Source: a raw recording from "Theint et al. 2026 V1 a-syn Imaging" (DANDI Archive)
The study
Lewy body dementias involve alpha-synuclein aggregates in cortical neurons and impaired visual perception. Thy1-jRGECO1a mice were injected in primary visual cortex (V1) with alpha-synuclein pre-formed fibrils, which seed aggregates, or a control solution, then imaged awake through a cranial window over the following months.

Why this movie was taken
It is one of many sessions recording spontaneous or visually evoked activity; nobody chose it for what it shows. Mouse 627, awake and head-fixed, 2 months after injection; fibrils or control is not stated. Two-photon imaging of upper-layer V1. jRGECO1a, a red calcium indicator, brightens in neurons and their processes when they fire; it does not report aggregates. Left: fluorescence. Right: the same field as dF/F against each pixel's 30th percentile, black 0% to white +60%; faint flickering grain is photon noise. By protocol, gratings drifting in one of 8 directions were shown to the opposite eye for 1 s, with 3 s of gray between; onsets and directions are not in the file. Clip 0 to 59.6 s, 150 frames, each averaging four 10 Hz raw frames (0.4 s), so faster changes are blurred. Pixels 1.1 µm. Rigidly aligned; depth motion and bleaching are uncorrected. The picture may be rotated or mirrored.

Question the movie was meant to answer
How does cortical alpha-synuclein pathology affect neuronal activity, here while the mouse views gratings?

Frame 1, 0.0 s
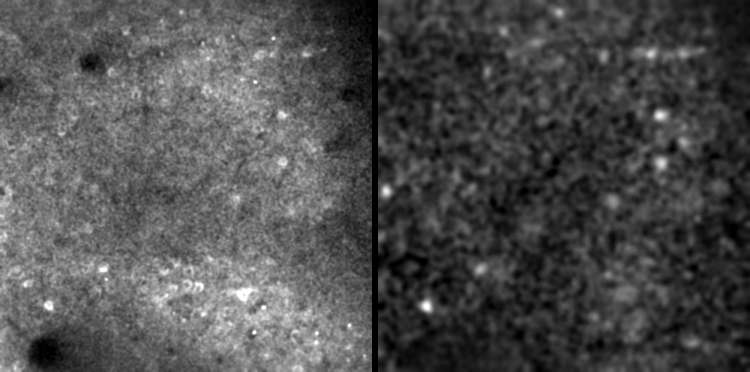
This is a patch of upper-layer visual cortex in an awake mouse, where Thy1-driven jRGECO1a sits mainly in excitatory pyramidal neurons. When one of these cells fires, calcium enters through voltage-gated channels and binds the indicator. The signal then fades quickly: half is lost in about 0.11-0.18 s in V1 of anaesthetised Thy1-jRGECO1a mice, and in about 0.4 s after viral expression [PMC6181368]. Each 0.4 s frame therefore mostly reports firing in the last half second or so, not single spikes. Cell bodies appear as small rings because the indicator is largely kept out of the nucleus. The haze between them is neuropil, the densely packed dendrites and axons, and the dark round gaps are probably blood vessels. Some tiny, steady bright dots may be indicator accumulated in lysosomes, known for jRGECO1a [PMC6181368], rather than activity.

In healthy V1, drifting gratings drive orientation-tuned subsets of neurons, while locomotion and arousal alter their gain. The experiment asks whether alpha-synuclein aggregates disturb that activity, but this mouse's treatment is unstated and aggregates are invisible here.

At this moment the neuropil is broadly raised, about 13% above its baseline, as shared synaptic input would produce, and a handful of compact, soma-sized spots stand well above it, including two neighbours. A thin beaded line is also raised, probably a dendrite or axon lying in the plane, though slight depth motion could contribute. Whether a grating is on cannot be told.

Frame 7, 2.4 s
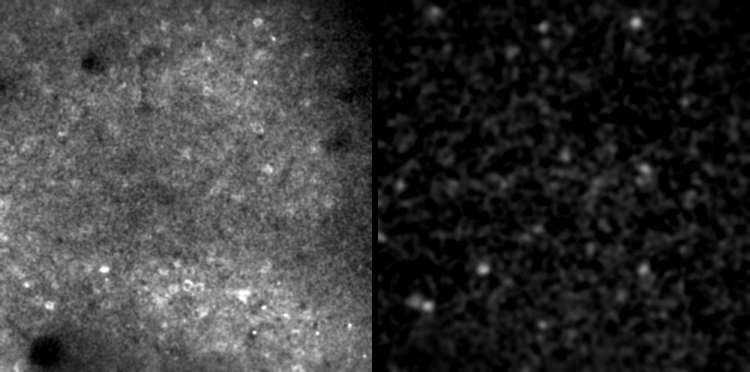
The raised neuropil fell by 0.4 s, from about 13% to 5% above baseline, then small groups of neurons fired in a staggered sequence and the patch fell quiet. The two neighbouring cells active at the start were near baseline by 0.4 s, and the beaded process also faded quickly, which fits either a decaying calcium transient or a brief depth shift. By 0.8 s a neuron near the field's edge had fired strongly. It stayed bright through 1.2 s and had largely decayed by 1.6 s, as others peaked at 1.2, 1.6 and 2.0 s. One cell beside the large dark vessel-like gap, already active at the start, dimmed and then surged again at 1.6 s, perhaps with a second burst. Steady dots dimmed by roughly a tenth over this stretch, so the tissue was probably shifting in depth, and that cell's long brightness may partly reflect focus.

The neuropil rose mainly in the cell-rich band, to about 15% at 1.6 to 2.0 s against 7-8% elsewhere, then fell across the field by 2.4 s, suggesting that shared synaptic input waned. A grating could have driven this episode, but spontaneous or arousal-linked firing could look the same. Repetition about every 4 s would favour the grating.

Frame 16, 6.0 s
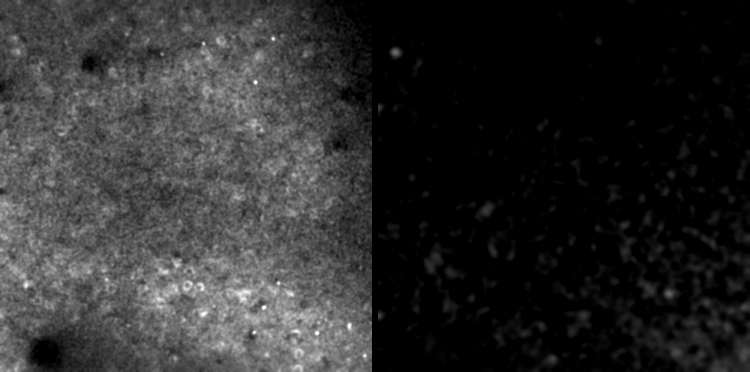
The patch's lull was brief: neuropil rose broadly, several scattered neurons fired, one neuron then fired hard, and activity sank into a trough of more than a second. At 2.8 s the neuropil reached about 11% above baseline in the band and outside it, the strongest rise here. At 3.2 s, after the neuropil had dropped, cells in the cell-rich band and well outside it were bright at once, and most had faded by 3.6 s. One neuron was an exception, dimming at 3.6 s and then surging to its peak at 4.0 s, which suggests a second burst. The neuropil rose modestly with that surge, to about 7% at 4.0 to 4.4 s, and had fallen below baseline by 4.8 s. By 6.0 s only one cell near the corner stood out clearly, with weak neuropil signal at the opposite corner.

Steady dots and fixed cell outlines changed most around 3.6 s, when the tissue probably settled at a new depth. They stayed similar from 4.8 to 6.0 s, so the trough itself is more likely a real loss of activity. The neuropil rises came less than 2 s apart, and the field was low when a 4 s repeat was due, so a grating-locked rhythm gains no support yet.

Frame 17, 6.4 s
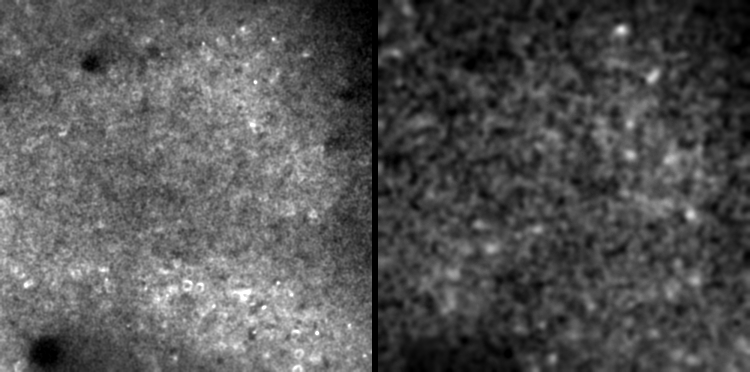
The patch rebounded within 0.4 s. The neuropil rose from about 4% below baseline to about 15% above it almost everywhere, and several scattered neurons stood out above that rise. So broad and fast a recovery could reflect a volley of shared synaptic input. The steady dots and the ring-shaped somata as a group are about as sharp as at 6.0 s, so a change of depth is unlikely to explain it.

The best evidence for firing is local. At least four compact, roughly soma-sized spots brightened well beyond their surroundings on the side away from the large vessel-like gap, and one coincides with a cell body now clearer in the fluorescence. Any single one could still include a cell that came into focus; a decay over the next second while neighbouring structures stay sharp would favour calcium. The corner cell prominent at 6.0 s has faded, consistent with its transient ending.

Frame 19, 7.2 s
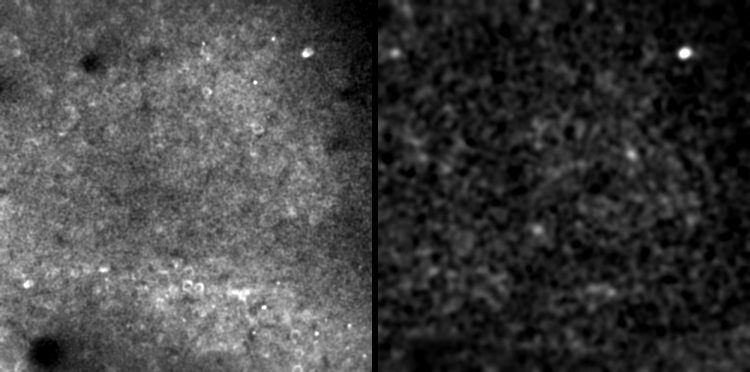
The rebound passed from one scattered set of neurons to another, then ended with one cell firing hard as the rest quieted. At 6.8 s the neuropil was at its highest, about 17% above baseline and more in the band. At least three of the compact spots from 6.4 s had faded while others brightened between the cell-rich band and the opposite side. By 7.2 s the neuropil had dropped to about 7%, probably as shared input waned, yet a cell near the dim corner climbed from a modest rise to the strongest signal in the field. A local surge against a falling background is good evidence for a burst of spikes.

One neuron just outside the band peaked at 6.8 s and was weaker but still visible at 7.2 s, as a decaying calcium transient should be. A similarly bright one vanished within 0.4 s, which this fast indicator allows if firing stopped early in the interval. Ring-shaped somata are easier to see at 7.2 s, but steady dots and the rings' own contrast hardly change, so fading haze explains this better than a depth shift.

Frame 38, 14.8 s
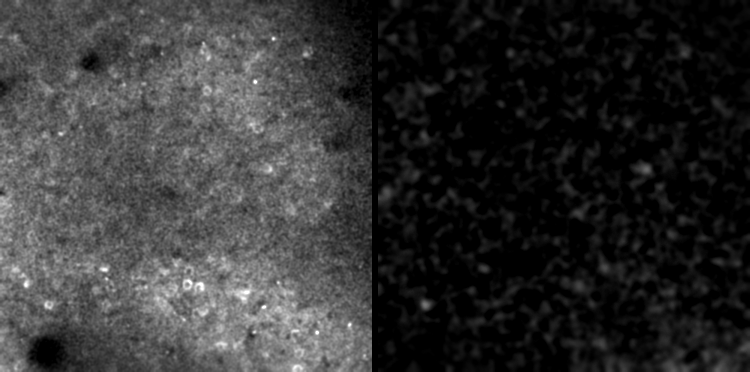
The patch kept cycling between scattered co-firing and quieter spells, with different neurons leading each time. Neuropil rose to about 11% at 8.0 s. The cell near the dim corner had lost its strong signal by 8.4 s, as an ended burst would, when two cells beside the large vessel-like gap were active. More neurons joined by 9.6 s. At 11.2 s the neuropil was again about 9% up and at least seven scattered spots stood out, including the corner cell again, suggesting shared drive from a grating or arousal. At 11.6 s a ring-shaped soma in the band fired hard.

By 12.4 s all this had subsided, leaving one strongly active cell near the edge. A cell-rich-band neuron became active at 12.8 s, kept its signal while neuropil dipped below baseline at 13.2 s, and peaked at 13.6 s as neuropil recovered. It was modestly active at 9.6 s too. The neuropil rises that began at 9.6 and 13.6 s match the 4 s stimulus period, but one repeat cannot establish locking.

At 14.8 s only weak spots remain, including one vessel-side cell active at 8.4 s. Many steady dots match those at 7.2 s although the neuropil is darker, so this lull probably includes a real loss of activity. The 13.6 s rebound argues against bleaching alone.

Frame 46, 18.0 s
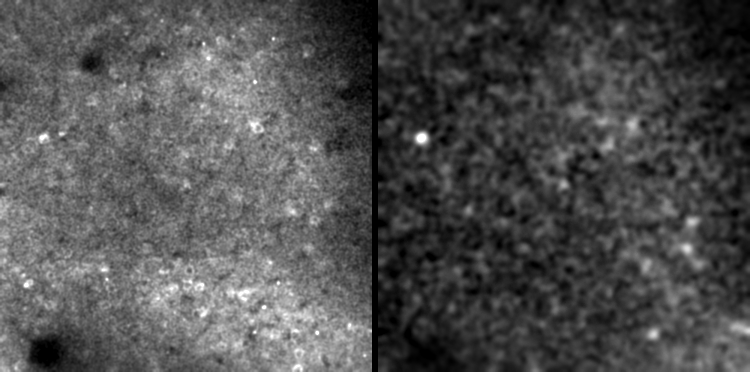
The patch stayed mostly quiet, sank to about 7% below baseline at 17.2 s, then swung into a broad rise that began by 17.6 s and was stronger at 18.0 s. During the lull, single neurons still fired. One near the active vessel-side cell flashed at 15.2 s and was gone by 16.0 s. A cell in the corner nearest the smaller vessel-like gap stayed bright from 15.2 to 16.4 s. As the indicator fades in a fraction of a second, that cell probably kept firing.

The two-step neuropil rise, from 7% to 13%, probably reflects shared input from a grating or arousal. At 18.0 s one neuron surged from near baseline within 0.4 s. The steady dot beside it had been visible throughout, so a burst of spikes is likelier than a focus change. Across the field, ring-shaped somata and dots kept their average sharpness, so a depth shift is a weak explanation for the rise as a whole; the edge streak may be a process lighting up or moving into the plane.

Neuropil rises began at 9.6, 13.6 and 17.6 s, exactly one stimulus period apart. Different neurons led each time, as changing directions would predict, but earlier rises were less regular, so grating locking is likelier yet unproven.

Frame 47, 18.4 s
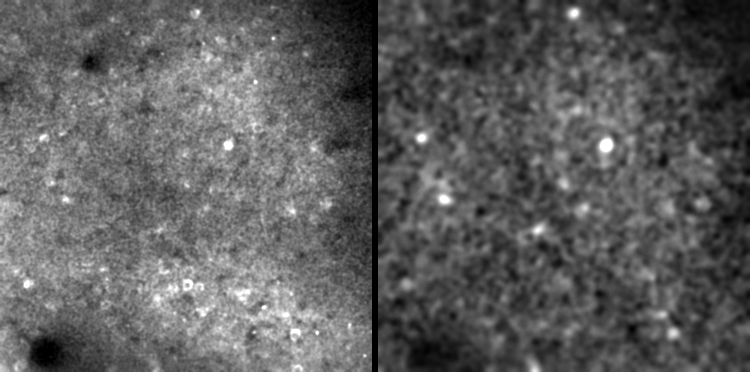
The broad rise is still building, and it has recruited a new, scattered set of neurons. By 18.4 s the neuropil is about 19% above baseline over most of the patch, the strongest rise so far, as continuing shared synaptic input would produce. One neuron in the middle of the field goes from near baseline to the strongest signal present. Two others, one on the side of the earlier surging cell and one at the far edge, brighten strongly too. The neuron that surged at 18.0 s is dimmer but still clear, as expected once its firing slows.

A bright ring-shaped soma near the new leader has almost disappeared, while one of a pair in the cell-rich band has brightened. Steady dots keep their brightness, so calcium changes in these cells are at least as likely as a new focus. The central neuron is the likeliest to have fired a burst, but a decay over the next second would be better evidence. The edge streak is gone within 0.4 s, which fits either a brief signal in a process or a small local shift.

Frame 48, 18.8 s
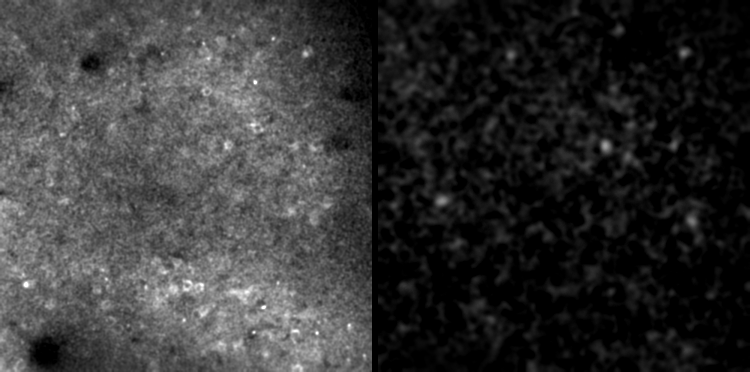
The broad rise has collapsed within 0.4 s. The neuropil falls from about 19% above baseline to about 2%, and to baseline in the cell-rich band, so shared synaptic input has probably waned. The indicator's reported half-decay is short enough for most of such a signal to go in 0.4 s [PMC6181368]. The ring-shaped somata near the central neuron are easier to see only because the haze has dimmed: steady dots are unchanged and the rings' own contrast has not risen, so movement in depth is not needed. The bright edge cell has vanished from the fluorescence as well.

The central neuron keeps a weaker, soma-sized signal after the neuropil around it has gone, and a ring-shaped soma is now visible there. That supports a real burst whose calcium is being cleared. One of the two active cells on the opposite side also keeps a remnant; its neighbour has faded out. A few faint new spots are too weak to call firing.

The rise lasted about a second, which would suit a grating.

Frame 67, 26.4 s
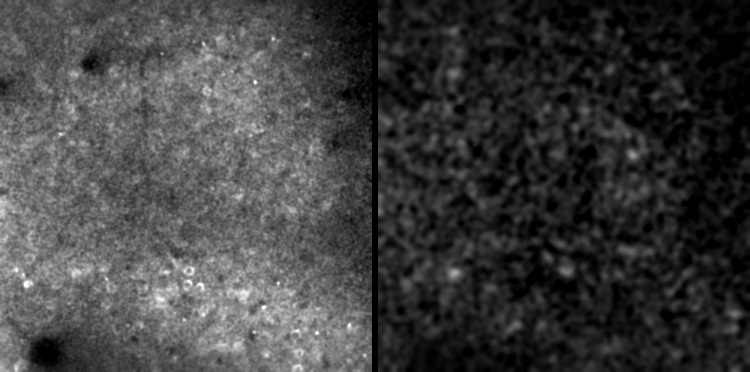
The patch again passed activity between small sets of neurons, then dropped abruptly and recovered modestly. At 20.8 to 21.2 s two cell bodies in the cell-rich band lit strongly while neuropil outside the band fell to baseline; both were gone by 22.4 s while the ring-shaped somata beside them stayed sharp. That is some of the best evidence so far for real bursts followed by calcium clearance. At 22.0 to 22.4 s neuropil rose to about 9%, more in the band, probably from shared input, and other neurons led, including one near the large vessel-like gap and one at the band's outer edge. It sank by 22.8 s, then rose again to about 8% at 24.0 s, with a cell near the smaller gap the clearest spot inside the field.

At 24.8 to 25.2 s nearly the whole field fell 6-8% below baseline. A few extra ring-shaped somata showed in the band, so a small depth shift could add to the quieting. The rebound by 26.4 s argues against bleaching, but only weak spots stand out.

The rises at 22.0 and 26.4 s roughly continue the 4 s spacing from 13.6 and 17.6 s, strengthening the case for grating drive, and changing leaders could reflect different directions. Extra rises near 20.4 and 24.0 s fall between those beats, so arousal or a response after the grating may add to it.

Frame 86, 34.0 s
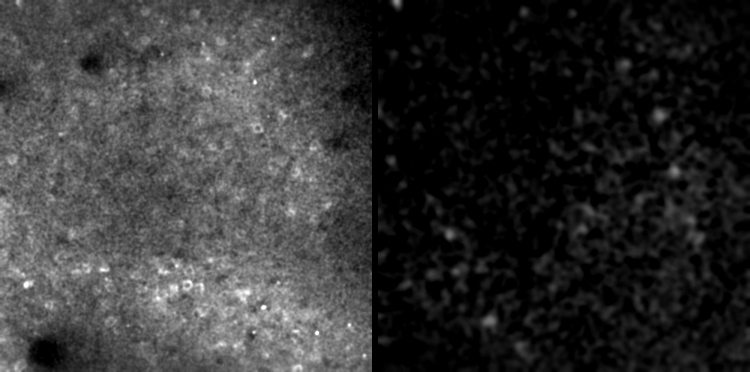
The patch fell quiet, fired together in a strong broad event, sank to its deepest trough so far, and then made a brief recovery that is already fading. By 27.6 s most cells and neuropil were near or below baseline, and at 28.8 s only the end of the cell-rich band showed a weak rise. At 30.4 s neuropil was about 11% up and several scattered neurons stood out, as shared excitatory input would produce. The rise was larger outside the band. By 31.6 s these leaders had faded and a few others were active.

At 32.8 s almost the whole field was about 11% below baseline. Many ring-shaped somata matched those at 27.6 s and the steady dots kept their brightness, so real quieting probably dominates.

Neuropil recovered to about 4% at 33.6 s and is down to 1% at 34.0 s. The brightest neuron of 30.4 s became active again at 33.6 s after being near baseline, suggesting a second burst. Rises near 22.0, 26.4, 30.4 and 33.6 s strengthen the case for grating drive, though onsets are coarse and arousal could contribute.

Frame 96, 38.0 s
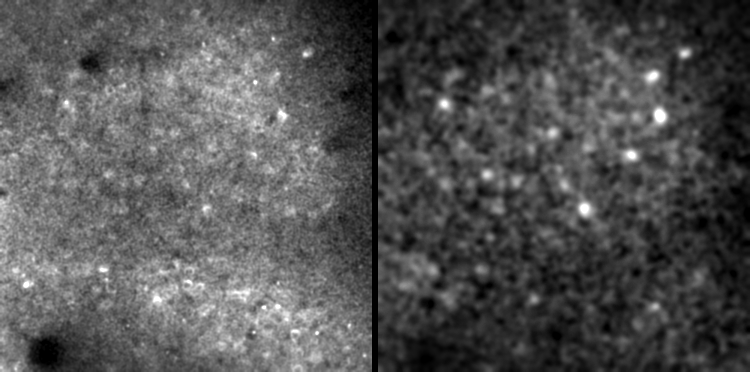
The patch idled with neurons firing nearly one at a time, then erupted into one of the strongest broad events so far. The brief recovery of 33.6 s had lapsed to baseline by 35.2 s. Against that quiet, single neurons led in turn: one at the edge at 35.2 s, one with a weaker neighbour at 36.0 s, and one in the cell-rich band at 36.8 s. The last kept a dim remnant at 37.2 s while nearby ring-shaped somata stayed sharp, as calcium clearance predicts.

The event began at 37.6 s, when neuropil jumped from below baseline to about 10% and one neuron already fired hard. By 38.0 s neuropil is about 15% up, most in the half away from the band, and at least six neurons fire strongly. The first leader is still among them; it had also been active at 30.4 and 33.6 s, so it has joined three rises about 4 s apart. Shared excitatory input probably drives this, perhaps a grating that suits these cells, although arousal remains possible. Ring-shaped somata and steady dots are as sharp as before, so a depth shift hardly explains so many bright cells together.

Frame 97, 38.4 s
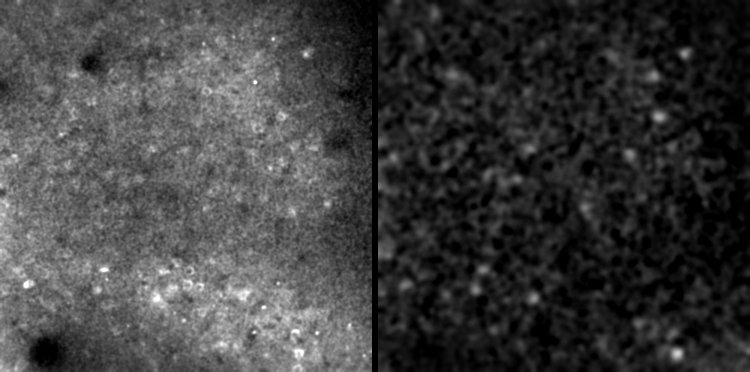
The broad event has passed its peak, and the neurons that led it are probably clearing calcium. At least four of the brightest cells at 38.0 s, all in the half away from the cell-rich band, keep weak soma-sized remnants in the same places. The strongest of them now lies over a ring-shaped soma, which supports a real burst in a cell body. The leader nearer the middle is only a faint smudge, and the one toward the smaller vessel-like gap has gone.

The neuropil has lost more than half its rise but still sits about 6% above baseline, so some shared input probably continues. A loss of this size in 0.4 s is well within the indicator's reported speed. Steady dots and ring-shaped somata are about as sharp as at 38.0 s, so no depth shift is needed. A few new spots light up in the band, including one over a soma, as activity shifts between neurons.

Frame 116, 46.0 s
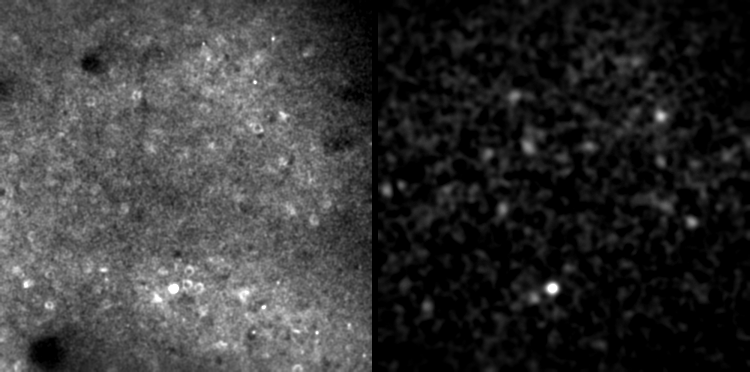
After the broad event the patch wound down slowly, fired together again, dipped, and then a small group of neurons fired very hard. Neuropil stayed about 5-8% above baseline until 40.4 s, with several neurons still strong at 39.2 s, and reached baseline only near 41.2 s. At 42.0 s it rose to about 13%, probably from shared input, with many active neurons in and outside the band, and by 44.4 to 44.8 s it had dipped slightly below baseline.

At 45.2 to 45.6 s two neurons in the middle of the field fired strongly while neuropil stayed near 2%. A neuron in the cell-rich band joined at 45.6 s and is the strongest at 46.0 s. The ring-shaped somata beside it were sharp at 44.8 s and still are, so a burst of spikes is likelier than refocusing. Its body looks filled rather than ringed, probably because cytoplasmic signal swamps the darker nucleus.

Its dimmer neighbour, and a soma on the opposite side, became active near 37.6, 41.6 and 45.6 s. The neighbour also fired at 43.2 s, but the opposite soma was quiet between. Recurrence in the same cells at 4 s steps supports grating drive, and would imply fairly broad tuning if directions changed.

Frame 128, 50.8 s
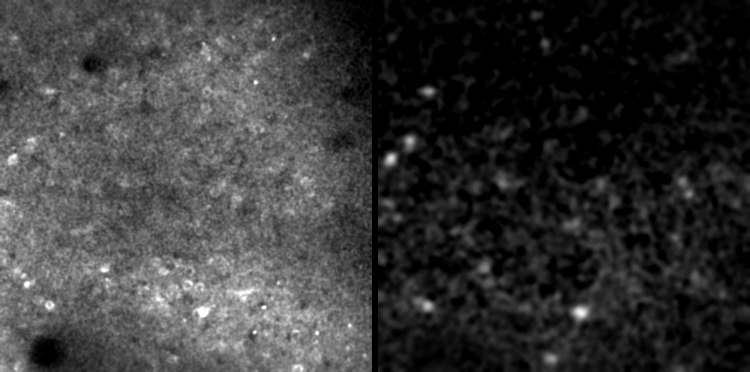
The patch made one short broad rise, fell almost silent for about two seconds, then one neuron fired hard and a wider group joined it. The band neuron that surged at 46.0 s was at baseline by 46.8 s while the ring-shaped somata beside it stayed sharp, as a brief burst and the indicator's fast decay predict. At 46.8 s several other neurons were moderately active, and at 47.2 s neuropil rose to about 8% while that cell's dimmer neighbour fired strongly again. By 47.6 s this had collapsed, and from then to 49.6 s few neurons stood out and neuropil sat at or just below baseline.

At 50.0 s a neuron at the edge fired strongly over quiet neuropil. By 50.8 s it is dimmer in the same place, as calcium clearance predicts. Its neighbour, a band neuron and a ring-shaped soma near the large vessel-like gap are now active, and neuropil has risen mainly in the band-side half, suggesting regionally uneven input.

The rise now starting follows the 46.8 to 47.2 s activity by about 4 s. The two cells that recurred from 37.6 s are not clearly active now, which a new grating direction could explain.

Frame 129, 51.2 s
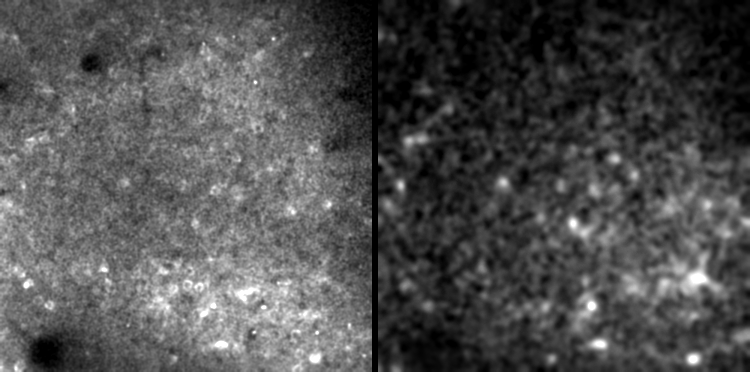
The broad event is still building, and a new set of neurons has taken over. Neuropil has risen across nearly the whole patch but most in the cell-rich band, to about 18% against 10% elsewhere, especially at the end away from the large vessel-like gap, so shared input probably remains regionally uneven. There a compact signal with short branches has appeared where little stood out at 50.8 s. It is probably calcium in a soma and its proximal dendrites, or at a dendritic branch point, since no distinct cell body is visible there in the fluorescence. Two filled cell bodies have also brightened lower in the band, probably after bursts.

The earlier band leader has nearly lost its signal while a spot right beside it has lit up, and the edge neuron has faded as a nearby process rises. Exchanges within 0.4 s are possible for this fast indicator, so different cells firing in turn could explain them, although a signal moving between such close neighbours could also involve slight movement. A pair of ring-shaped somata and several steady dots in the band stay sharp, so refocusing is unlikely to explain the band's activation.

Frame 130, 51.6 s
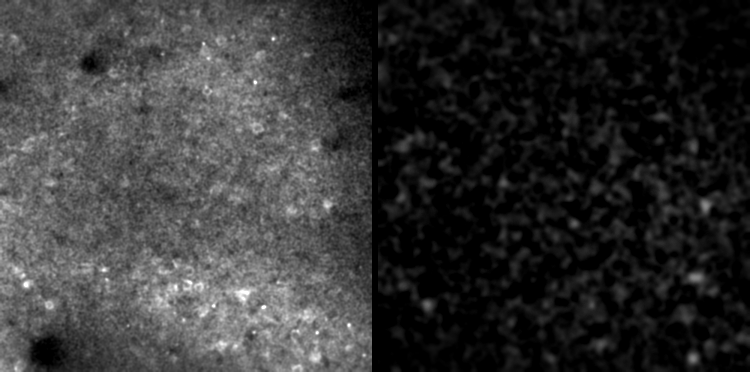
The broad event has collapsed, and its lead neurons are left with only weak calcium signals. Neuropil falls from clearly raised to about 2% above baseline across the patch, including the band region where it had been strongest, so shared input has probably waned.

The branched structure keeps a dim, compact core in the same place while its branches have gone. Thin dendrites generally clear calcium faster than a soma, but the branches could also have left focus, and no distinct cell body shows there yet. The central spot and one of the two filled band neurons also keep dim remnants in place, supporting real bursts; the other has almost gone.

A drop this deep within 0.4 s is compatible with the indicator's fast decay. Steady dots keep their brightness and ring-shaped somata as a group have not sharpened, so a depth shift is not needed. Allowing for that decay and the 0.4 s averaging, input probably ended near or just after 51.2 s.

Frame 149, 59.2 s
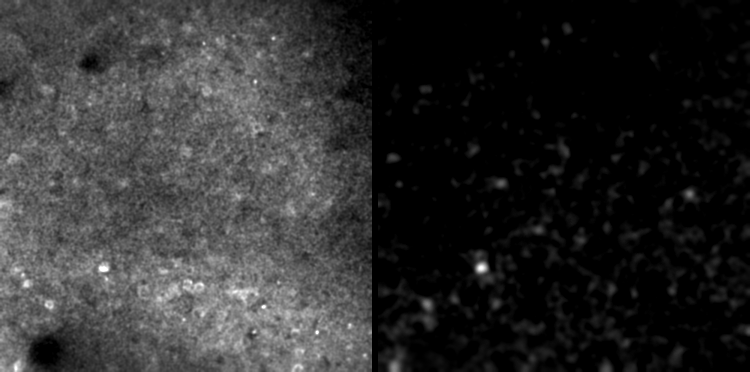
The patch cycled through two broad rises and two deep troughs, and now one neuron fires hard while most of its surroundings stay quiet. After a trough at 53.2 s the neuropil recovered from 54.0 s and was about 6% up almost everywhere at 55.2 s. A ring-shaped soma between the band and the smaller vessel-like gap led, and two cells near the large gap were also bright. All had gone by 56.8 s, when nearly every pixel was below baseline, 8% on average. The paired ring-shaped somata stayed sharp, so real quieting probably contributed.

At 57.6 s, about 4 s after the previous recovery began, neuropil was about 7% up again and many neurons fired, led by the same soma away from the band that joined the 30.4 and 38.0 s events. This beat was brief, falling to 2% by 58.0 s, and argues against bleaching.

One neuron on the side away from the large gap was active at 54.0 and 58.0 s but not clearly between, supporting a grating rhythm. An edge neuron also fired strongly at 57.2 and 58.4 to 58.8 s. A signal near the large gap appeared at 58.8 s and has surged at 59.2 s. It probably reflects a burst in a cell body, but it overlies a steady bright dot, and other dots and rings have dimmed by about a tenth, so a depth shift could add to it.

